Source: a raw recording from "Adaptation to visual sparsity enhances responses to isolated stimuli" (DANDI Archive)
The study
The authors use two-photon microscopy to image genetically targeted neurons of the motion-vision pathways in the optic lobe of living, head-fixed Drosophila viewing light and dark patterns. They ask how these neurons adapt to stimulus sparsity, that is, whether contrast changes are rare and isolated or dense.

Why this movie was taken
It is one of many recordings covering several cell types; nobody chose it for what it shows, and it may be uneventful. L3 lamina neurons (postsynaptic to photoreceptors) express GCaMP6f (brighter = more calcium) in a female, 2-7 days old. One optical plane. Top panel: fluorescence. Bottom panel: difference from each pixel's median in the clip (grey none, white brighter, black dimmer). The clip is about one minute (0 to 59.69 s, 195 frames), starting 1.9 min into a 15 min recording. Four raw frames are averaged per frame; times assume 13 frames/s, though the file also carries a conflicting rate of 3. Background was subtracted and images smoothed, the bottom panel more. Stimuli and their times are not recorded, nor is the scale; orientation may be rotated or mirrored. Speckle is photon noise, paired black and white edges may be tissue motion, and faint stripes stray stimulus light. No bleaching correction was made.

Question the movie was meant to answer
Does calcium in L3 neurons change during visual stimulation, and if so where, when and in which direction?

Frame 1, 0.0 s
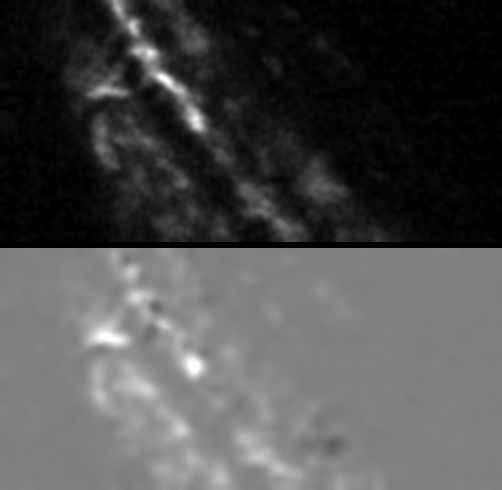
L3 neurons carry luminance information from the fly's eye into the motion pathways, one cell per lamina column. Photoreceptors release histamine onto them, so from other work light hyperpolarizes L3 and dimming depolarizes it, raising calcium in axon terminals in medulla layer M3. Unlike the more transient L2, L3 holds a sustained, luminance-dependent signal and passes it to neurons such as Mi9 and Tm9, which feed the ON and OFF motion circuits. The recording asks whether GCaMP6f in these cells rises or falls as patterns change.

The beaded diagonal band is probably a row of neighbouring L3 terminals seen side-on, each bead a column's terminal; the fainter strands and patches beside it may be axons, other L3 arbors or out-of-focus tissue, and I can't assign them firmly.

At this moment many of these processes hold more calcium than their median for the minute: one terminal partway along the band, a short process beside it, the strands nearby and the band's dimmer far stretch. A small patch on the opposite flank is below its median. The unevenness could mean columns viewing different luminances, but paired light and dark edges along the upper band suggest slight tissue displacement, and later bleaching would also make an early frame look high.

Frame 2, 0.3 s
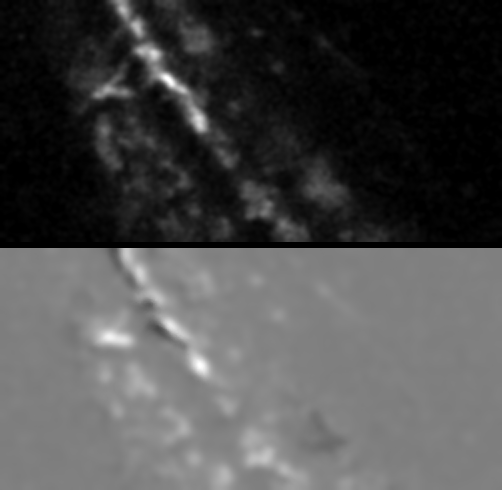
L3 calcium probably dips in some processes over this third of a second, although the brain also moves under the microscope. The terminals of the upper band and the short process beside them shift the same way by a similar small amount, and each stretch of the band now has a bright edge backed by a dark one. Neighbouring columns responding to a pattern would not produce that pairing, so the paired edges are probably brain movement in the living fly.

Once that shift is allowed for, the strands lose about half of their excess and the short process about a quarter, while the upper band and the far stretch hardly change. The terminal partway along the band slips a little but stays well above its median, as does the short process. GCaMP6f can report a fall this quickly, and brighter light reaching some columns would produce one by hyperpolarizing L3. A small change in focal depth could dim thin strands too, so one step like this is weak evidence of a response to light.

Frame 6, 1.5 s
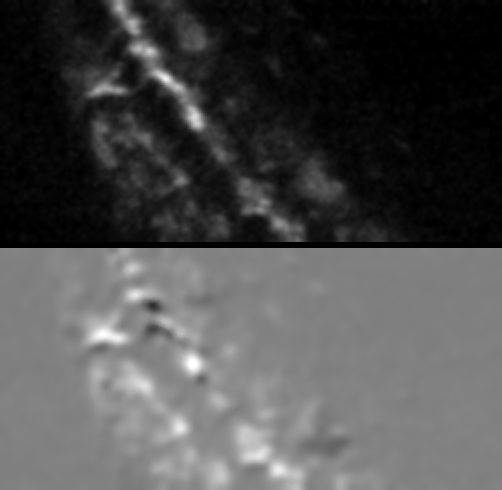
L3 calcium probably swings up and down in many processes at once while staying well above the one-minute median. Once brain movement is allowed for, the short process, the strands and the terminal partway along the band rise at 0.6 s, sink through 0.9 to 1.2 s and recover by 1.5 s, when the far stretch reaches its highest level so far. Swings of a few tenths of a second are within GCaMP6f's reach, and alternating dimming and brightening would drive them by depolarizing and hyperpolarizing L3.

The brain also swings back the other way. By 1.5 s the band, the short process and the flanking patches have moved together, and the light and dark edges on the upper band have changed sides, which fits movement of the living brain rather than neighbouring columns answering a pattern. When the band passes near its usual position at 0.9 s the edge pairs largely vanish, yet the excess in the terminal and the short process persists, so sideways motion doesn't explain it. Tissue moving in depth could still add to the shared swings, and without stimulus times I can't separate them.

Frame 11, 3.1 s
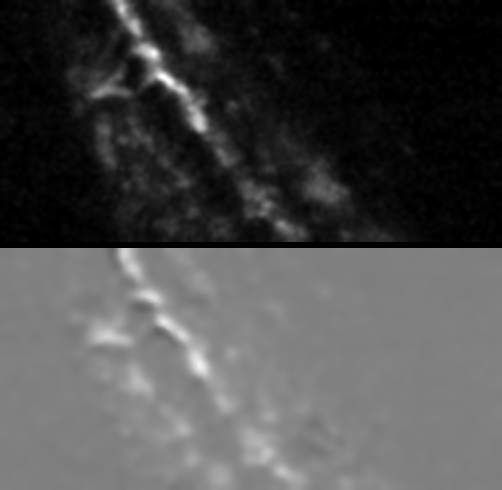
Calcium probably rises and falls together again across the L3 processes, still well above the one-minute medians. The upper band climbs to 2.5 s and the short process and strands stay high until then; by 2.8 to 3.1 s all of them have dropped, the strands to about half their excess and the short process not much more. The light-dark edges on the band at 2.8 s show the brain moving, but allowing for sideways shift leaves the shared decline in place.

A common course in neighbouring processes fits one luminance change seen by many columns, with brighter light restoring histamine and hyperpolarizing L3. The side arm of the short process dims more than its oblique link to the band, so its change of form can come from unequal calcium in its branches, though brain movement through the focal plane remains possible. The terminal partway along the band stays about half above its median throughout, the best candidate so far for sustained calcium.

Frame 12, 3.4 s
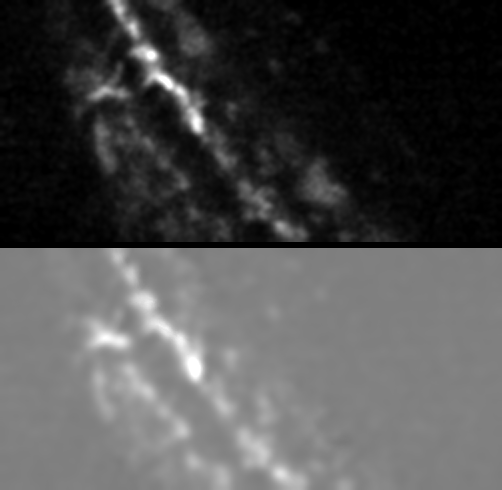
Most L3 processes gain calcium together in this third of a second: the band, the short process beside it, the strands and the far stretch. The terminal partway along the band rises from about one and a half times its median to one and three quarters, and the short process passes twice its own. The brain has shifted slightly and the dark edges that lined the upper band have nearly gone, but allowing for that shift leaves the jump almost unchanged in these processes, so realignment isn't the main cause. Only the top of the upper band barely rises.

A dimming seen by many columns would raise calcium this way, by cutting photoreceptor histamine release, and GCaMP6f is fast enough to show it. The large patch on the opposite flank brightens only slightly, so either it scarcely responds or the tissue has tilted or moved a little in depth.

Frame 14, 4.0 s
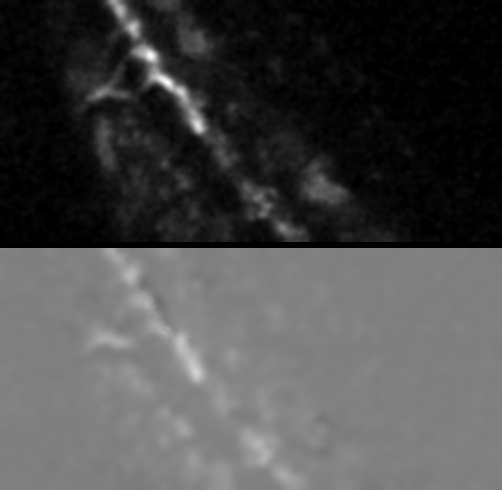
Calcium probably falls back in many L3 processes at once here, undoing the shared excess at 3.4 s. The band, the short process and the strands weaken by 3.7 s and more by 4.0 s, returning toward their medians without dropping below; the short process and strands each keep only about a third of their excess. The first step comes while the band has almost no light-dark edges, and the fall remains when sideways movement is allowed for.

A passing dimming followed by brighter light would produce this: L3 would depolarize, then hyperpolarize again, and several tenths of a second suits GCaMP6f's decay. Depth motion still competes, because by 4.0 s the short process looks thinner, its side arm fading relative to its oblique link. The patches on the opposite flank change much less, so any response isn't shared by everything in view. The terminal partway along the band also loses about half of its excess, so its calcium isn't simply constant.

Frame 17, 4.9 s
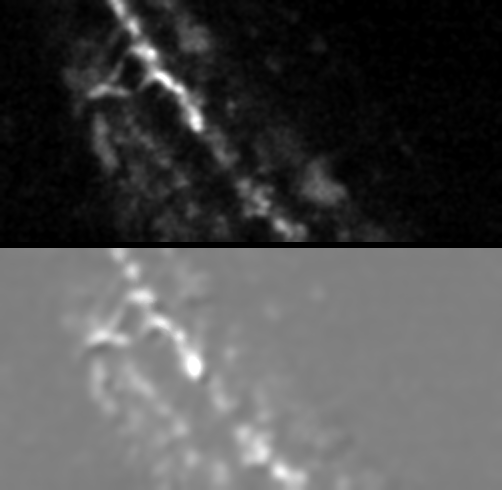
Calcium probably rises again in many L3 processes together, and this time it lasts. By 4.3 s the band, the short process and the strands are all further above their medians, after which the strands waver while the band keeps climbing. By 4.9 s the terminal partway along the band has regained nearly the excess it had at 3.4 s, and the far stretch has risen too. Few dark edges accompany this, so sideways motion explains little of it, and bleaching can only lower the signal.

A dimming seen by many columns would depolarize L3 by cutting photoreceptor histamine release, and a rise held over half a second suits its sustained luminance signal. Depth motion isn't excluded: the oblique link sharpens at 4.9 s, a dark rim lies under the short process, and the large patch on the opposite flank barely joins in. With a similar rise at 3.4 s, this could be a repeating stimulus or repeated brain movement; two rises can't decide.

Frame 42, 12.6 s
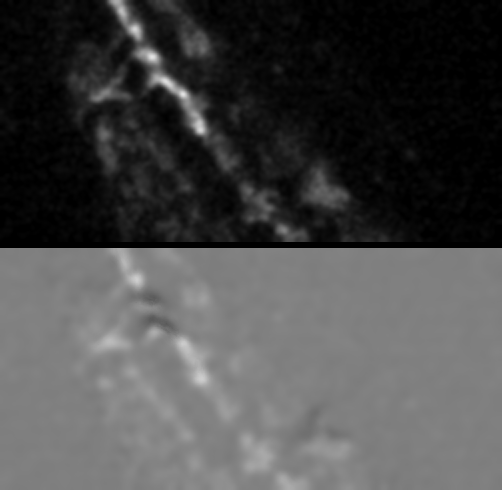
L3 processes hold calcium well above their medians throughout these seconds. The far stretch and the short process sit at roughly twice their one-minute medians, the strands and the terminal partway along the band at about one and two-thirds, and the upper band at about one and a half, while the large patch on the opposite flank stays within about 15% of its own. A raised level kept this long in one set of processes but not their neighbour isn't bleaching or simple sideways movement.

A sustained signal is what L3 should give to a dark or dim scene; in other recordings L3 calcium stays up for seconds after luminance steps down (PMC8967382). On top of it many processes dip together and recover, clearly at 5.5 and 7.1 s, and the middle of the upper band sags near 10 s and recovers by 11.4 s. Repeated brief brightenings could do this, as could brain movement.

After a peak at 11.7 s everything falls by 12.6 s, the short process and strands to about a third of their peak excess, while the middle of the upper band reaches its median. Dark edges return as the brain shifts, but the fall remains when the shift is allowed for. The large patch doesn't dim appreciably, so a general loss of light is unlikely; tilt or depth motion is not excluded.

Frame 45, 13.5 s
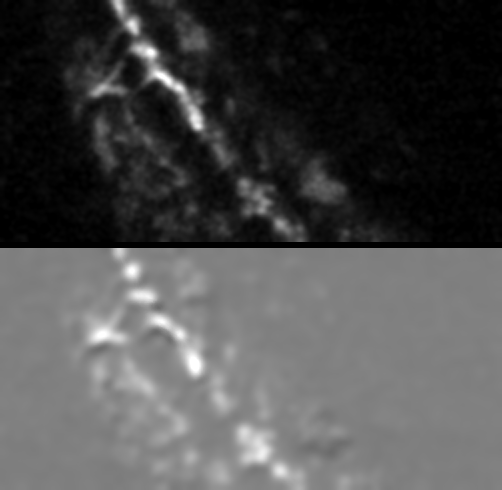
L3 calcium probably recovers across many processes after the low at 12.6 s. By 12.9 s the short process, the strands and the band's far stretch have risen together; they hold or waver at 13.2 s, then climb again by 13.5 s, when the terminal partway along the band once more stands out. The middle of the upper band, which had sunk to its median, recovers too.

Renewed dimming would depolarize L3 and raise calcium this way, and bleaching cannot. The brain drifts throughout, with the upper band's dark edges changing sides by 13.2 s, but both steps remain when that drift is allowed for, so they are about equally good candidates for calcium. At 13.5 s the beads also look crisper, and better focus may add something. The large patch on the opposite flank, about level with its median, does not take part, which fits columns viewing different luminance, a structure that doesn't respond, or tilt.

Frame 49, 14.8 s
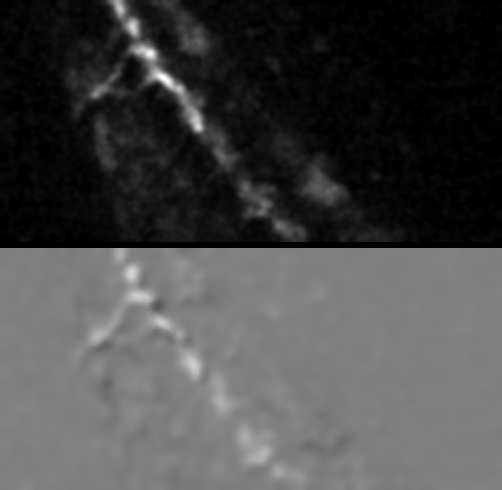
L3 calcium probably peaks across many processes and then falls quickly. The band, short process, strands and far stretch are highest around 13.8 to 14.2 s, with the far stretch and short process more than twice their medians and the band's excess nearly continuous. All have weakened by 14.5 s and drop further by 14.8 s, the strands to about their medians and the short process to about a fifth above its own.

Brighter light after a dark period would do this, restoring histamine release, hyperpolarizing L3 and letting calcium clear at a pace GCaMP6f can follow. The fall starts before dark edges return to the upper band and remains when sideways movement is allowed for. The short process loses its side arm while its oblique link also fades, so unequal calcium loss in its branches can explain the change of form. Depth motion still competes, but the large patch on the opposite flank sinks by only about a tenth, far less than the rest.

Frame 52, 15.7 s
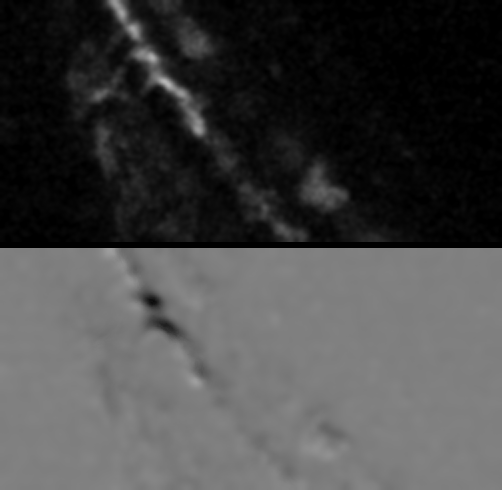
The raised calcium that L3 has held since the start now collapses across the band, the short process, the strands and the far stretch. The far stretch fades stepwise from well above its median to slightly under it by 15.4 s, with no strong paired edges; the short process and strands end about a tenth below theirs, and the terminal partway along the band loses its excess. All of these passed the halfway point of the fall that began after 14.2 s within about a quarter of a second of one another, the strands and short process slightly first. It is the largest change so far.

Brighter light would do this, holding L3 hyperpolarized and letting calcium clear over about a second. A switch from a dark or busy stimulus to a brighter one is a guess that fits such a shared step, since no stimulus times are known.

The middle of the upper band drops furthest, to about a quarter below its median. The brain swings one way at 15.1 s and back by 15.4 s, reversing the dark edges, yet the dip remains when that is allowed for. A depth change could deepen it, but the large patch on the opposite flank stays near its median and does not blur, which argues against depth motion as the cause of the whole collapse.

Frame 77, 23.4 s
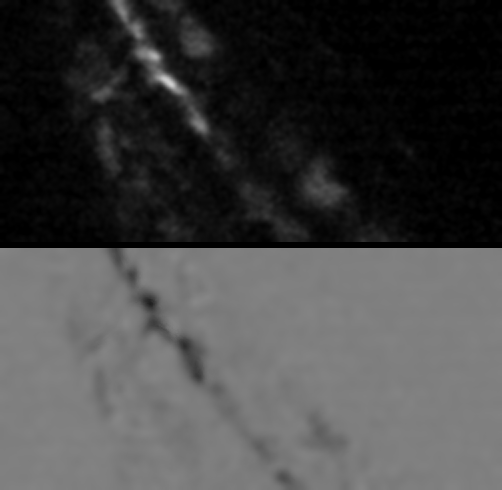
L3 calcium stays near its new low level after the collapse, with one small shared rise and then a deeper fall. From 16 to 20 s the band, strands and far stretch hover about or slightly below their medians, and the mid-band dips of 15.7 s have largely gone by 16.9 s. A rise begins at 20.9 s and reaches most processes at 21.5 s, about a fifth above the median in the band; bleaching can't produce it, and a brief dimming that depolarizes L3 could.

The band falls again between 21.5 and 23.4 s. At 22.2 s the far stretch is already below its median, while the terminal partway along the band is about at its own, carrying a light-dark pair from sideways movement. By 23.4 s that terminal and the far stretch are about 30% down, almost without bright partners. Brighter light could do this. However, the large patch on the opposite flank loses about a fifth within two-thirds of a second, before most of the band's fall, and stays down. It took little part in the earlier changes, so a shift in depth or tilt probably contributes here.

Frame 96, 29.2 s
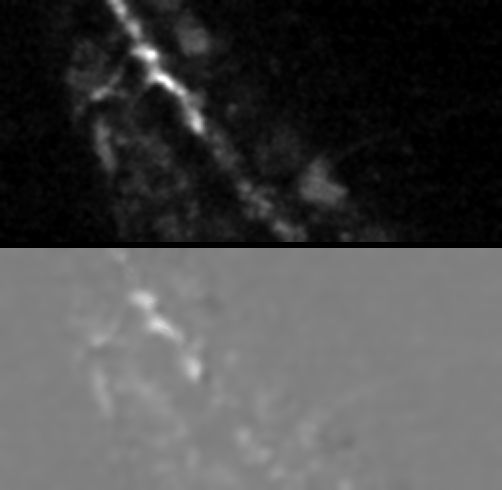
L3 calcium probably stays low along the band for about five seconds, then rises in many processes within a second. Between 23.4 and 28.3 s the band is mostly below its median, though a single brief rise at 25.5 s lifts the terminal partway along it to about a fifth above, with the other processes following weakly, before all sink back. Sustained brighter light would keep L3 hyperpolarized and its calcium low, and a short dimming could cause the interruption.

By 28.9 s the middle of the upper band leads a stronger rise, and by 29.2 s the short process, strands and far stretch have joined it, each roughly a fifth to a quarter above its median, although the top of the band lags. Dimming would depolarize L3 in this way; bleaching cannot, and the few dark edges leave little to sideways shift. The rise is much smaller than the raised level of the first 14 s. The large patch on the opposite flank recovered gradually in the preceding seconds and adds only a small increase here, so it hardly shares the rise, and depth motion remains possible.

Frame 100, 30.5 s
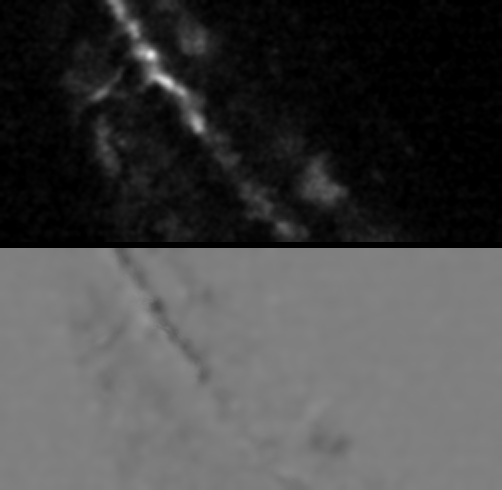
L3 calcium probably peaks in the band around 29.8 s and then falls back within about 0.7 s, as fast as the fall after 14 s but from a much lower peak. Two adjacent stretches partway along the band lead the final climb to about 40% above median, while the short process and far stretch rise with them. By 30.2 s the band has lost much of its excess, and by 30.5 s the band, short process and far stretch all lie slightly below their medians.

Brighter light after a brief darker period would do this, restoring histamine release, hyperpolarizing L3 and letting calcium clear. The fall isn't synchronous, however: the strands already fade at 29.8 s, while the band still climbs, and dip below their medians by 30.2 s. That lead is about a fifth of a second, shorter than one frame. Columns viewing different luminances could be staggered like this, or calcium could clear faster from thin processes; tilt or depth motion is a further possibility. Sideways shift contributes little, because the loss remains when it is allowed for. The large patch on the opposite flank dims by about a tenth without having shared the rise.

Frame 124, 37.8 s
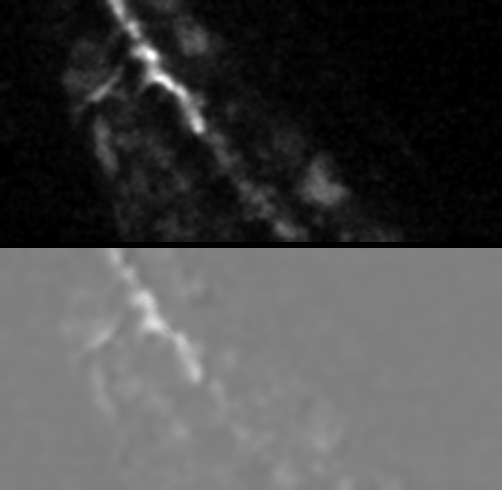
L3 calcium stays low for most of six seconds, with brief rises in between, and then climbs across many processes by 37.8 s. The short process lifts at 32.6 s, and at 33.5 s it reaches about 40% above its median while the strands, far stretch and terminal partway along the band join weakly; a smaller shared rise follows at 34.8 to 35.1 s. Each lasts only a few tenths of a second, and the middle of the upper band, which carries paired edges from brain movement, is back about a fifth below its median at 34.2 s.

By 37.8 s the band's excess is nearly continuous and almost free of dark edges, and the short process, strands and far stretch rise by similar fractions. That fits dimming that depolarizes L3; bleaching cannot do it. The large patch on the opposite flank joins weakly, so better focus may help.

The larger rises near 21.5, 29.8 and 37.8 s are about eight seconds apart, with smaller ones near 25.5 and 33.5 s roughly halfway between. Such spacing hints at a repeating stimulus, and the brain's sideways movement doesn't share it, but so few cycles can't establish one.

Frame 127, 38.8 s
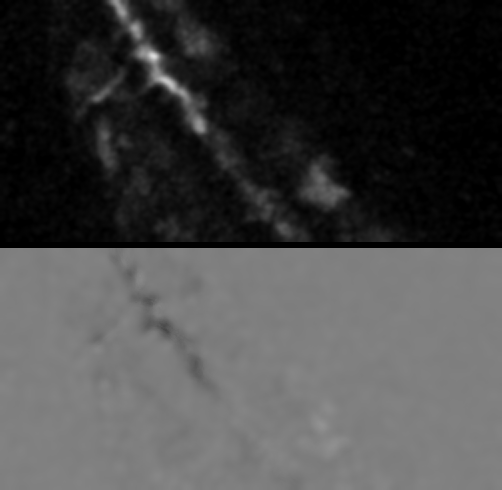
L3 calcium probably falls from its peak to slightly below the median along the upper band within a second, the third such fast drop after those near 14 and 30 s. The strands and short process go first, reaching about their medians by 38.2 s while the upper band is still high. The same order at 29.8 s makes that lag less likely to be chance. Brighter light reaching different columns in turn could produce it, by restoring histamine release and hyperpolarizing L3, but so could tilting tissue.

The brain shifts at 38.5 s, giving the band paired light and dark edges, so I can't time its own fall precisely. By 38.8 s the band and oblique link are dark with almost no bright partner, so sideways movement alone doesn't explain the loss. The band's beads stay fairly distinct, which argues against strong defocus. The large patch on the opposite flank stays slightly above its median, so the fall isn't field-wide, and a small depth change remains possible.

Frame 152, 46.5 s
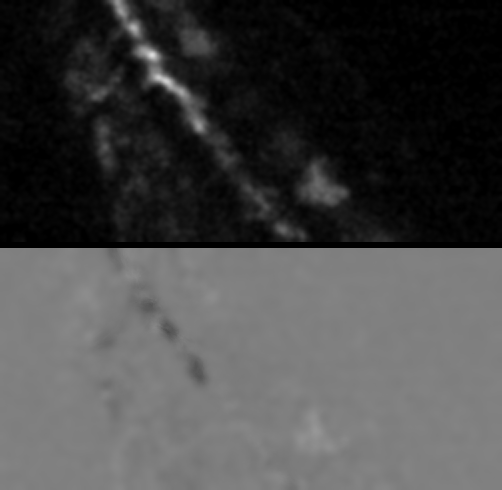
L3 calcium probably stays low along the upper band for most of these eight seconds, which suits a sustained response to brighter light, with histamine holding the cells hyperpolarized. At 40.0 s the loss is nearly continuous along the band, has little bright partner, and faintly includes the far stretch and the large patch on the opposite flank. Gradual bleaching could also lower the band this late, though not the reversals.

One short rise interrupts this: at 42.2 s the short process reaches about a quarter above its median, and the strands, far stretch and the terminal partway along the band rise by a tenth or more, then all fall back by 43 s. A brief dimming could cause it. It comes about four seconds after the rise at 37.8 s, like the smaller rises between the larger ones before.

The deep dip in three neighbouring terminals at 45.2 s is probably largely movement through depth: the brain shifts farther than usual, the band's form departs from its usual appearance, and the large patch brightens slightly. Most of the dip reverses by 46.5 s, when the terminals are slightly below their medians and the patch slightly above its own. No new large rise has appeared by then.

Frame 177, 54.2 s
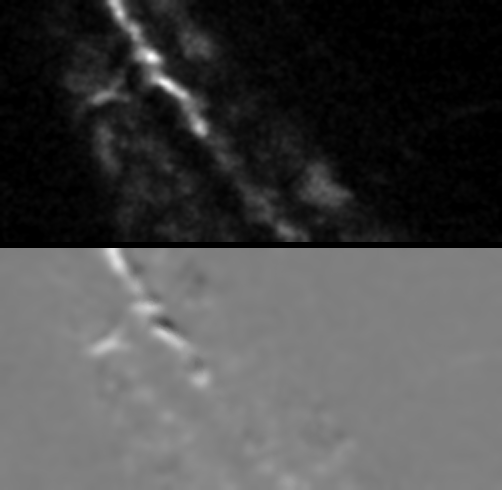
L3 calcium stays close to its low level with several short rises rather than one long one. At 47.1 s the band, short process and strands all rise by about 10 to 20% and drop back within a few tenths of a second, about nine seconds after the large rise near 38 s, so the loose eight-second spacing roughly continues. Similar small rises follow at 49.5 to 49.8, 50.5 and 52.9 s. Brief dimmings that depolarize L3 could raise calcium this way, and bleaching cannot.

By 54.2 s the short process is more than 40% above its median and the band 10 to 20% above. Dark edges line the band as the brain shifts, but the rise remains when that is allowed for. The side arm and oblique link of the short process brighten together.

The large patch on the opposite flank follows a slower course of its own: about a fifth above its median near 47.7 s, still raised at 50.5 s, below it at 52 s and about level at 54.2 s. It doesn't pulse with the L3 band, so it may be tissue that responds differently or drifts slowly through the focal plane; depth motion or tilt remains a competitor for the smaller rises.

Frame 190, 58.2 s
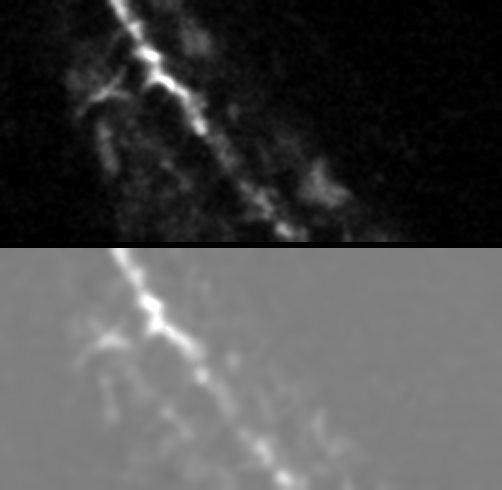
L3 calcium swings up and down several times here, faster and higher than in the preceding low period, and ends with its broadest rise since the early high level collapsed. After a low at 54.8 s the band, short process and far stretch rise together at 55.4 s, fall at 56.0 s and rise more at 56.6 s, when the short process is nearly 60% above its median. They sink again around 57.2 s, the lower terminals most while those near the oblique link stay high, and by 58.2 s the band, short process, strands and far stretch are all raised, almost without dark edges.

The rises at 54.2, 55.4 and 56.6 s are about 1.2 s apart. Alternating dimming and brightening would depolarize and hyperpolarize L3 this way, and GCaMP6f can follow swings of about a second; a change to denser stimulation is a guess that would fit. Such a strong late rise also argues against bleaching as the main cause of the early excess.

Depth motion remains possible: the tissue looks crisper at 58.2 s, and the large patch on the opposite flank is also about 17% above its median. The side arm of the short process reappears with each large rise, so its change of form probably follows calcium at least in part.

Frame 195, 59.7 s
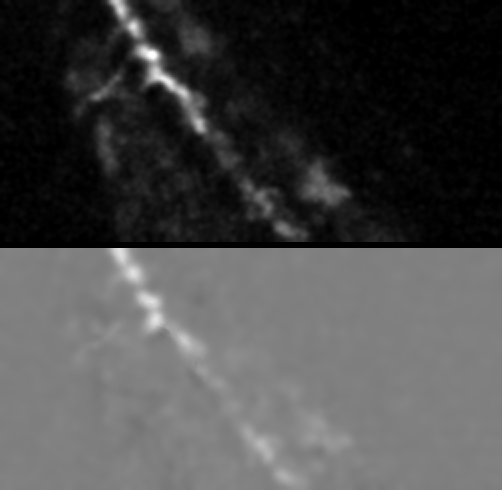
L3 calcium probably peaks until about 58.5 s and then drops over the next half second, but this time the band keeps a clear excess. By 58.8 s the strands are near their medians and the short process has lost half its excess, so the fall begins before the sideways shift that is clearest at 59.4 s. The strands again lead slightly, as near 30 and 38 s. By 59.7 s the upper band has recovered to about 40% above its median, with the far stretch still raised.

Brighter light could do this by hyperpolarizing L3, with the band's remaining calcium reflecting a smaller or briefer luminance change. Depth motion still competes, because the large patch on the opposite flank stays nearly a fifth above its median.

Over the minute, L3 calcium very probably changes in both directions. The main change is a raised level over the first 14 s, proportionally strongest in the short process and far stretch, that collapses within about 1.5 s; a long low period with brief rises follows, and faster, larger swings end the clip. Without stimulus times I can't assign any of these to light.

